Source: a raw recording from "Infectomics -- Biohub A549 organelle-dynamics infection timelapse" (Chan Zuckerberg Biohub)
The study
Live human A549 lung adenocarcinoma cells carrying a fluorescent organelle reporter are filmed in 3D on Mantis, a correlative label-free and light-sheet microscope, with and without virus. With this marker the conditions are uninfected control (wells B1, B3) and dengue virus, MOI 5 (wells B2, C2).

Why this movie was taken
It is one uninfected control field (well B1; no virus or vehicle added) of a collection made to follow organelles during infection. Top panel: light-sheet fluorescence, green = TOMM20 (mitochondria). A viral sensor (magenta) is listed, but this well shows only background there, so its cells appear to lack it. Bottom panel: label-free phase of the same field, one plane. 125 frames, 10 min apart, from 4 h to 24.67 h after the other wells were infected (taking the archive's time as the first frame); 0.185 µm per pixel. Fluorescence is a projection that may not span the full cell depth, with fixed contrast and gamma 0.7; the brightest parts can saturate. Bleaching, drift and focus are not corrected. Fields of one well can overlap, so they are not independent replicates.

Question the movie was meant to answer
Without virus, how do the mitochondria (distribution, shape, brightness) and the cells (shape, movement, division, death) behave over about 21 h, as a baseline for the infected wells?

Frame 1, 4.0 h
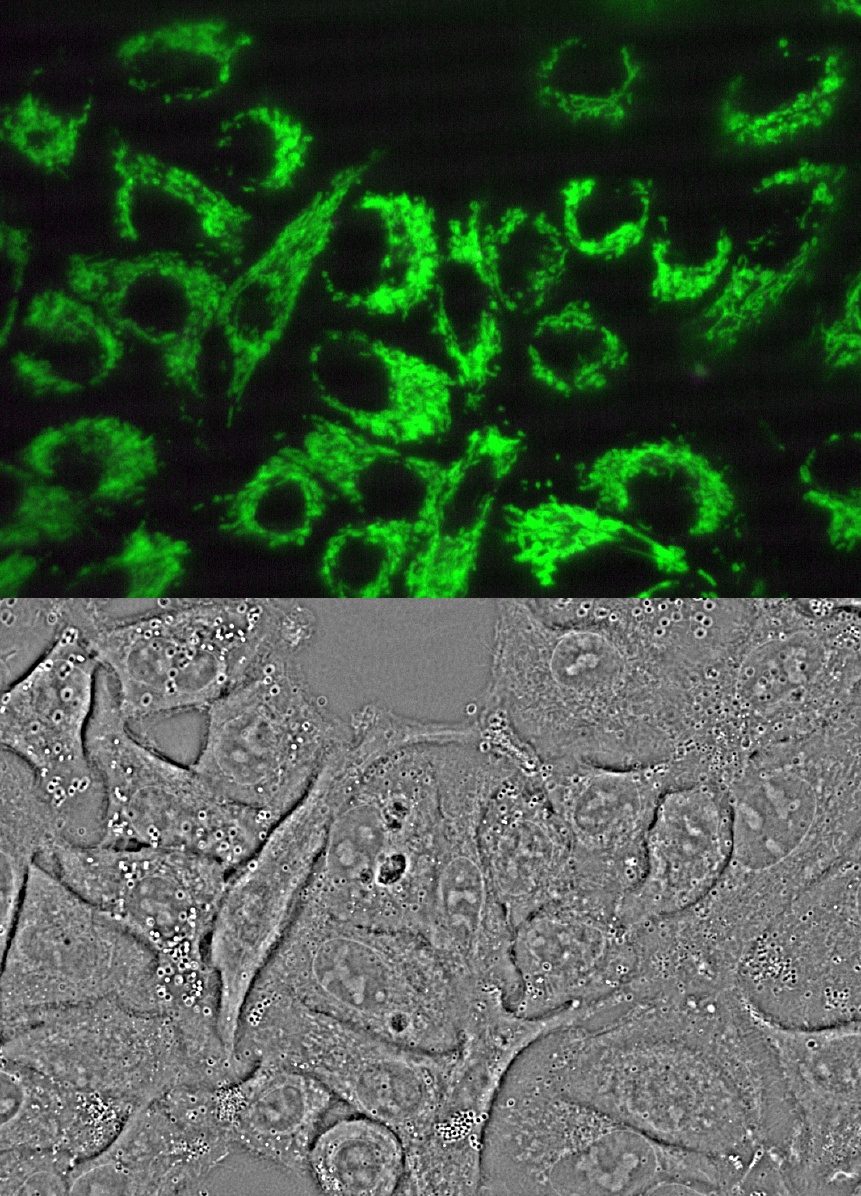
These are A549 cells, an epithelial line from a human lung adenocarcinoma, growing as a nearly closed sheet. TOMM20 is a receptor of the import complex in the mitochondrial outer membrane, so its reporter shows where mitochondria are and how they are shaped, but not how hard they respire. In cells generally, motors carry mitochondria along microtubules while fusion and fission set their length, and the network is shared out at division. Dengue is known to remodel mitochondria in other work; this virus-free well should show how much change comes from growth, crowding, migration and imaging alone.

At the start the population looks healthy and mostly in interphase: spread cells have intact nuclei with prominent nucleoli, and a cell-free gap leaves room to spread. Mitochondria gather around the nucleus, often as a one-sided crescent, perhaps marking the microtubule-organising side, and leave much of the thin periphery sparsely populated. A spindle-shaped cell aligns its filaments along its long axis, while others carry shorter, dotted or densely packed mitochondria, so varied shape is already part of the baseline. Many cells hold refractile droplets, probably lipid or lamellar-body-like stores, and two have dark inclusions, possibly vacuoles with engulfed material. One compact, rounded cell may be poorly spread or near division.

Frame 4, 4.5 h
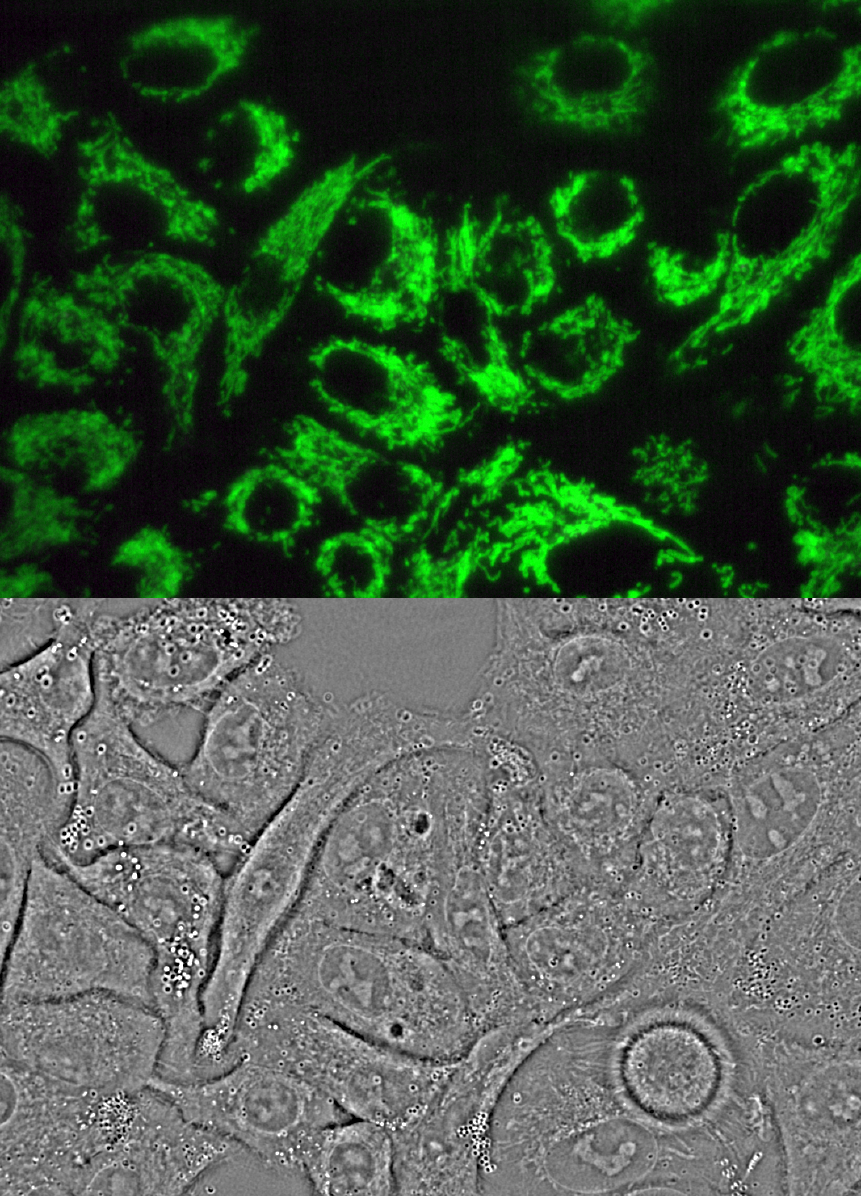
One of the large, flat cells has entered mitosis. At 4.0 h its nucleus was already granular and lacked the prominent nucleoli of its neighbours, suggesting prophase. It stayed flat until 4.2 h, then became a sphere within one 10-min step, leaving radiating retraction fibres that mark its old footprint and probably still anchor it. In dividing cells generally, cortical actomyosin tension and osmotic pressure drive such rounding and make room for a spindle. Its perinuclear mitochondrial crescent has become a loose cluster of short, curved tubules, as expected when mitochondria disperse for sharing between daughters. The cluster's dimness need not mean TOMM20 loss, since the taller cell may extend beyond the imaged depth. No separating chromosomes are visible yet.

The compact cell noted earlier is flattening with its nucleus intact, so spreading now looks likelier than imminent division. Elsewhere mitochondria shift but stay perinuclear; the blur and recovery at the right follows focus, not network remodelling.

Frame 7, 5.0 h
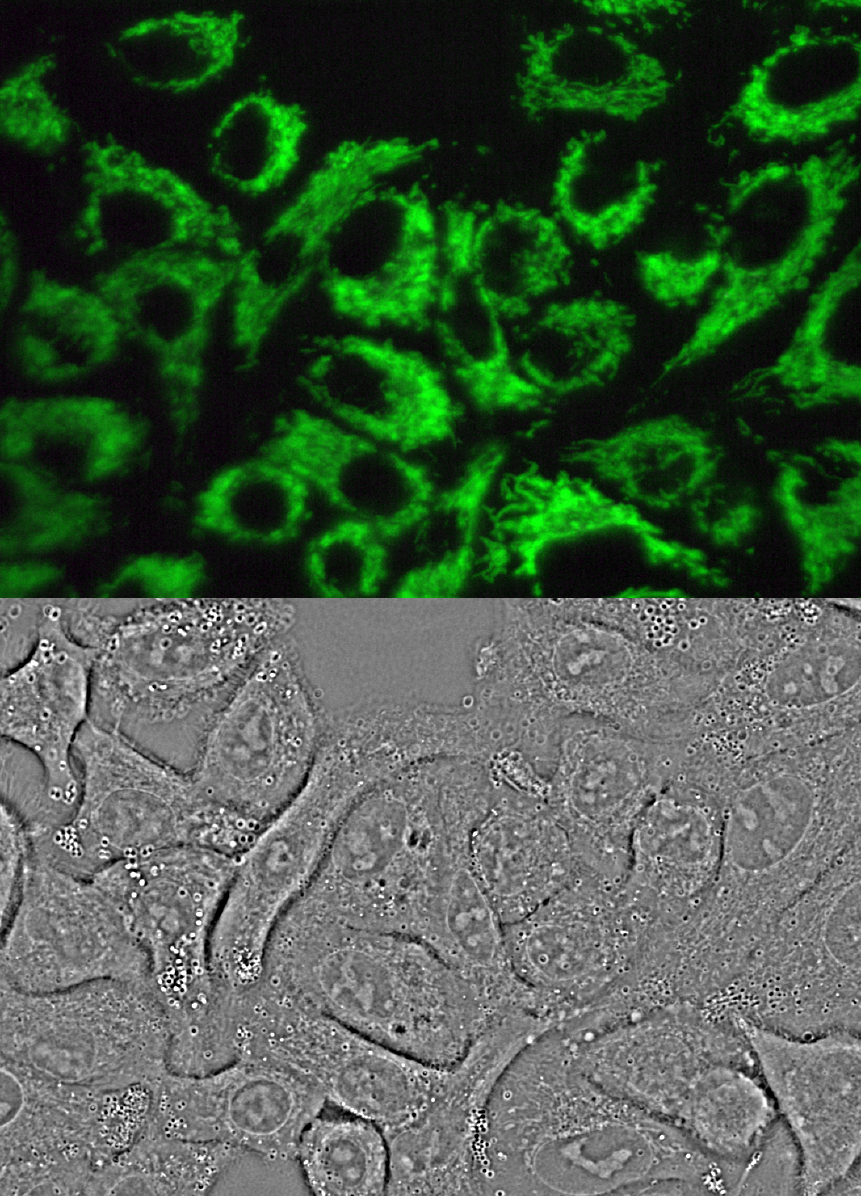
The rounded cell has left mitosis and appears to have divided. Its smooth sphere was covered in blebs at 4.7 h, and by 4.8 h a large, spreading daughter and a small, blebbed one lay side by side. Blebbing at mitotic exit is common in other cells, where the tense cortex gives way locally and releases pressure. The furrow and chromosome separation fell between frames, so division is inferred from the outcome.

Both daughters carry mitochondria, but the network looks unequally shared. The larger already has filaments around a darker centre, probably a re-forming nucleus. The smaller held a few in a ring, and by 5.0 h it is broader, consistent with flattening. Some of the inequality may reflect different heights, or a truly uneven division.

The spindle-shaped cell has drawn in its tail while its mitochondria moved toward the cell-free gap, consistent with migration. Mitochondria look smoother across the field at 5.0 h because focus softened.

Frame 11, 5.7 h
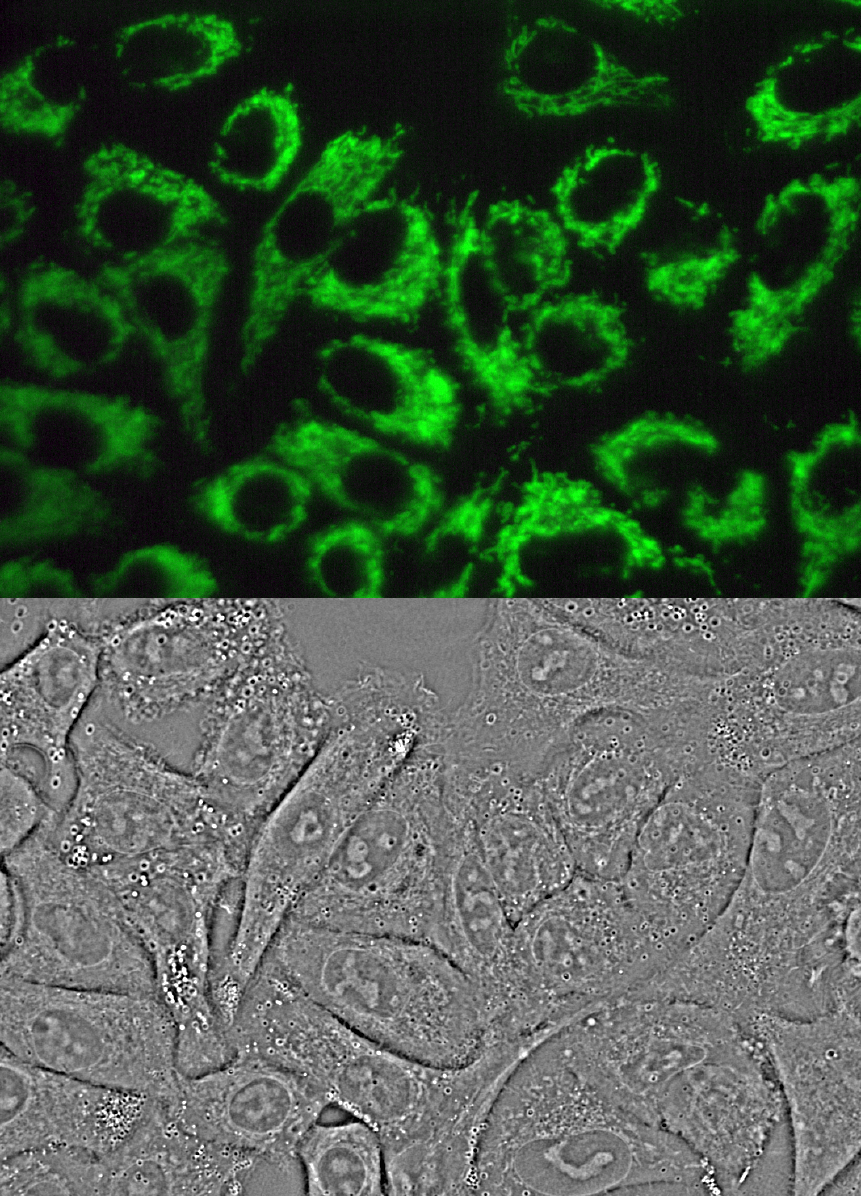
The two daughters have settled back into interphase. Both now lie flat, the upper one with clear nucleoli, and each gathers its mitochondria into a crescent on the side of its nucleus facing away from its sister. This emerged gradually from about 5.3 h, probably as rebuilt microtubules organised the network. The smaller daughter's fuller crescent shows that the uneven sharing at 5.0 h was at least partly height and incomplete spreading.

Two cells cut by the field edges have probably passed through mitosis as well. The right-hand one was flat, with long branching filaments, at 5.2 h; by 5.3 h it was a raised body packed with short mitochondria behind retraction fibres, and at 5.7 h its edge is blebbed. At the left edge a rounded, fibre-fringed cell shows a blebbed body at 5.5 h and a spreading one by 5.7 h. Their furrows lie out of view.

In the two inclusion-bearing cells the dark bodies have almost gone, and mitochondria fill the holes they made in the upper cell, so these are probably vacuoles that come and go. The spindle-shaped cell ruffles at the gap as its nucleus and mitochondria shift that way. The smoother mitochondria at 5.7 h reflect softer focus.

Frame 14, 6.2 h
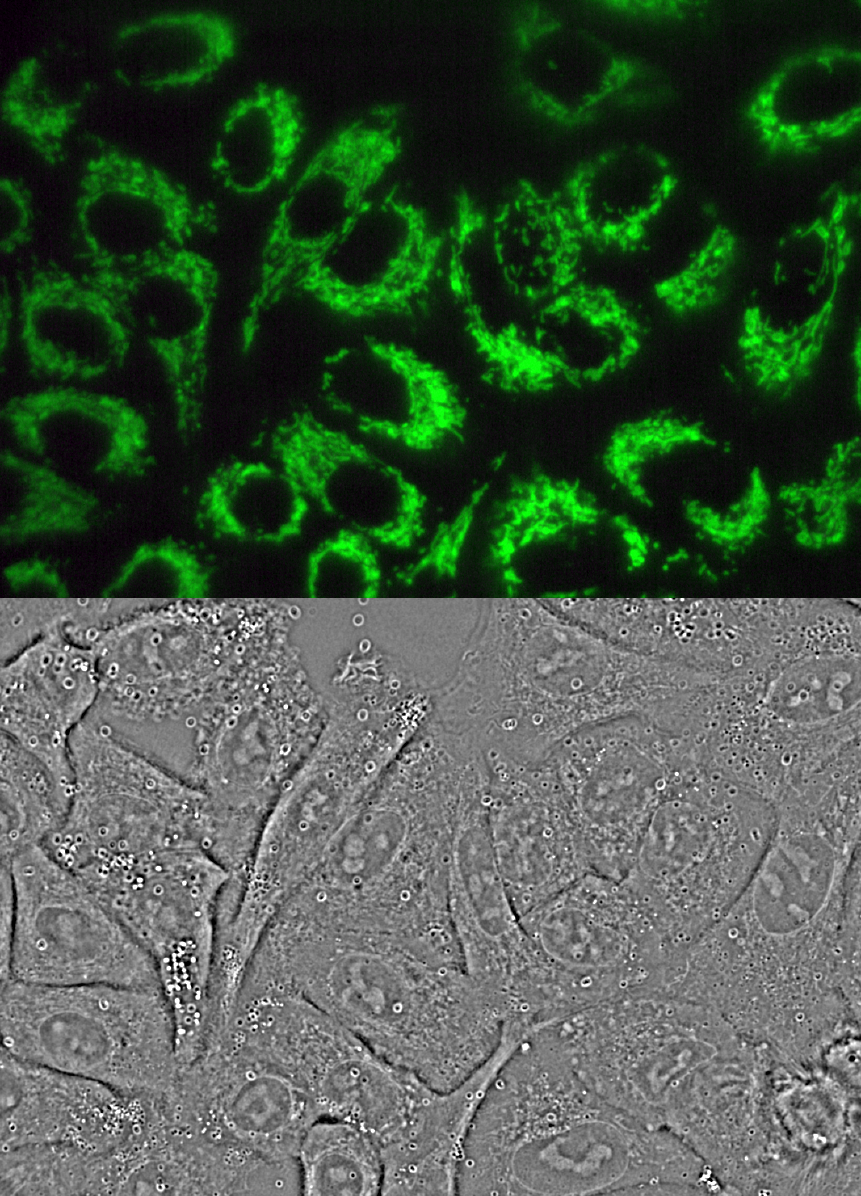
A second cell inside the field is going through mitosis, a neighbour to the right of the two new daughters. At 5.7 h it was flat, with mitochondria around a dark nuclear area and no distinct nucleoli. By 5.8 h it had contracted to an angular, raised body, and by 6.0 h to a sphere. By 6.2 h its surface is blebbed and a second rounded profile lies beside it, so it is probably dividing, although the field edge hides part of it. Its mitochondrial ring broke into short, scattered pieces in the sphere, then became a broader, irregular cluster. The similar pace and sequence to the first division suggest a normal cycle rather than stress.

The right-edge cell that rounded earlier follows the same course: it spreads back into the field as a raised edge at 5.8 h and is flat by 6.2 h, its mitochondria returning with it, so mitosis fits better than a simple retraction. At the left edge, a re-spread cell shows a mitochondrial ring around a dark centre by 5.8 h. The first pair keep their opposed crescents, while a narrow cell beside them gathers its mitochondria into a lengthwise bundle, probably along aligned microtubules. Individual tubules look clearer elsewhere because focus recovered.

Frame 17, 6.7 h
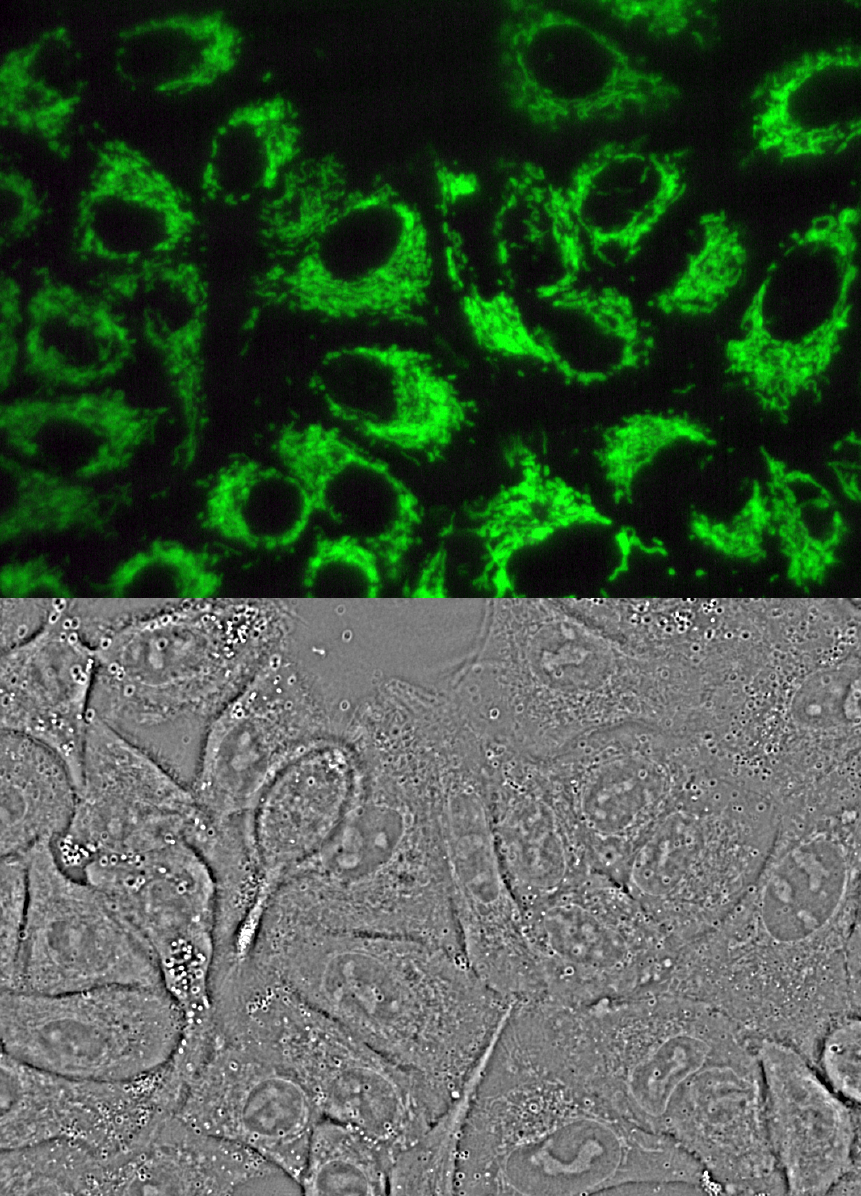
The spindle-shaped cell has abandoned its stretched, migratory form. It narrowed and thickened through 6.5 h, then within 10 min drew its front back from the gap and became a raised oval with a thin, still-attached tail. Actomyosin contraction and weakened adhesion at the front probably drove this. It could be mitotic rounding, since nucleoli are no longer clear, but the lopsided shape and absence of visible chromosomes leave simple retraction open. Its long mitochondrial filaments have collapsed into a dim, compact patch, partly because the taller cell may exceed the imaged depth. A flat, finely ridged sheet now faces the gap, probably its neighbour's lamella spreading into the vacated space.

The second division is now well supported: one daughter became smooth and angular by 6.3 h and has mitochondria encircling its probable nucleus, while its likely sister remains rounded at the field edge. The first pair keep their opposed crescents, so that arrangement persists after spreading.

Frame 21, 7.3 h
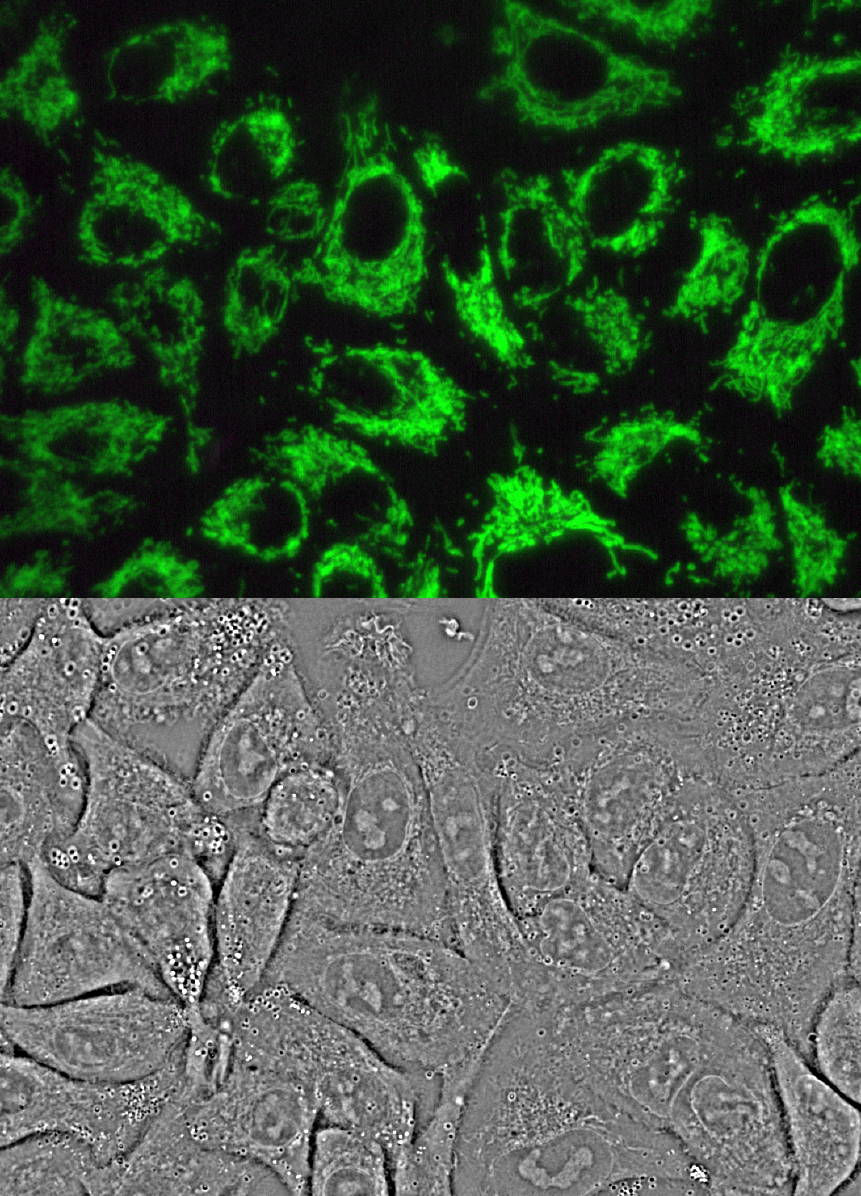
The former spindle-shaped cell has divided, so its rounding at 6.7 h was mitotic and not the simple retraction I left open. It was a single oval at 6.8 h, and by 7.0 h two rounded bodies lay end to end roughly along the mother's old long axis. In other cells, spindles often align with interphase shape through retraction fibres, which may explain this orientation. The daughter on the old tail side flattened into a narrow, angular cell by 7.3 h, perhaps following remaining adhesions, while its sister is still compact and textured. Both inherited mitochondria, which now form thin tubules looping around a dark centre, probably the new nucleus.

The neighbour beside them is polarising toward the gap: its front is ruffled, its nucleus has turned upright, and mitochondrial filaments now extend ahead of the nucleus, probably along microtubules. The second division's edge daughter has also become less spherical, consistent with spreading. The mitochondrial blur at 7.2 h was focus.

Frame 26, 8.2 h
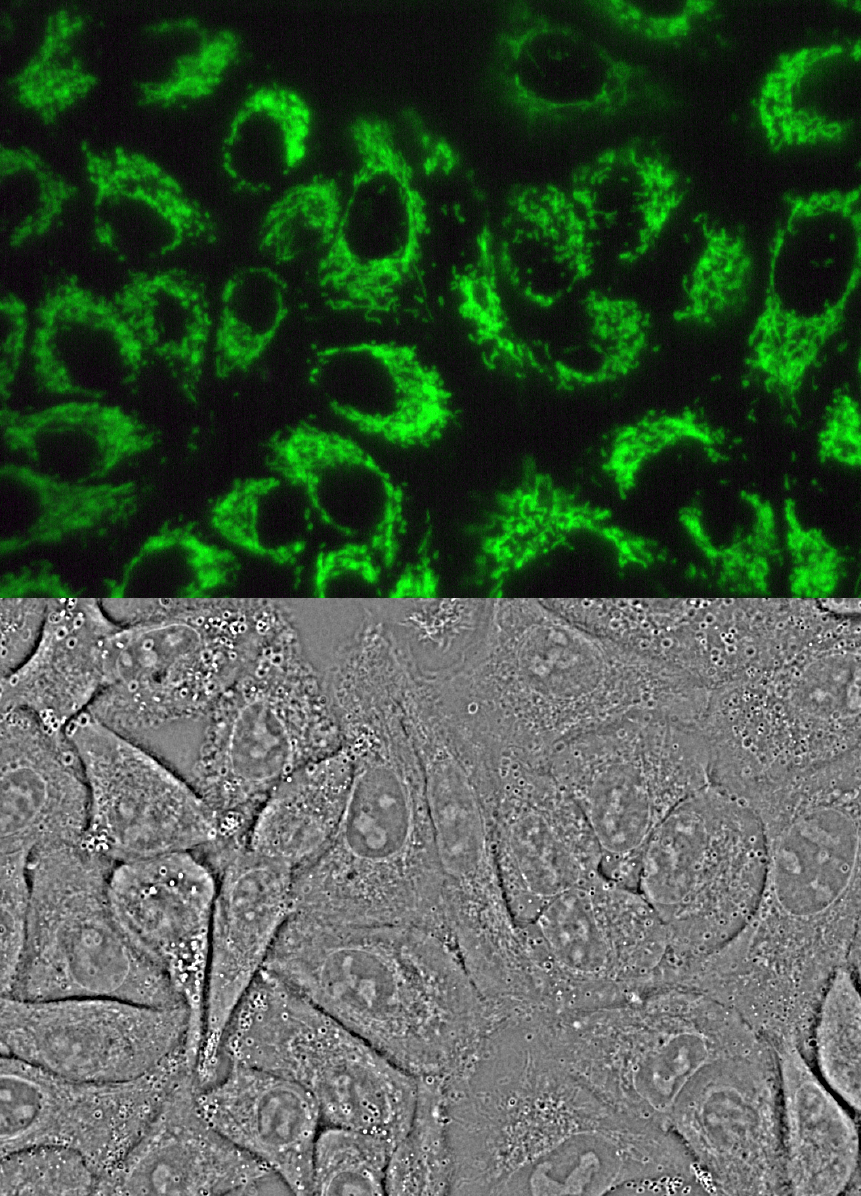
The third pair of daughters has returned to interphase, completing the same exit as the earlier divisions. The compact sister was still round at 7.7 h, became oval by 7.8 h and is now an angular cell fitted between its neighbours. The narrow sister keeps a long tail on the mother's old tail side, consistent with persistent adhesion there. Their mitochondria have expanded from thin loops into fuller, one-sided networks, probably as microtubules rebuild and the cells flatten. The droplet-rich cell beside them has also spread, its raised edges fading as its droplets disperse.

The lower inclusion-bearing cell makes a short-lived vacuole. A granular oval appears beside its nucleus at 7.5 h, is ring-bound at 7.8 h with matching holes in the mitochondrial network, and has faded by 8.2 h as mitochondria fill in; fluid uptake and release by an endolysosome or macropinosome could do this. The same cell draws a mitochondrial strand out of its tail by 8.0 h while the tail persists, so transport and cell shape can uncouple.

In the cluster across the sheet, one cell joins separate patches into a C around its nucleus. The polarised cell at the gap has lost its dense frontal ruffle, with filaments still ahead of its nucleus, so protrusion fluctuates.

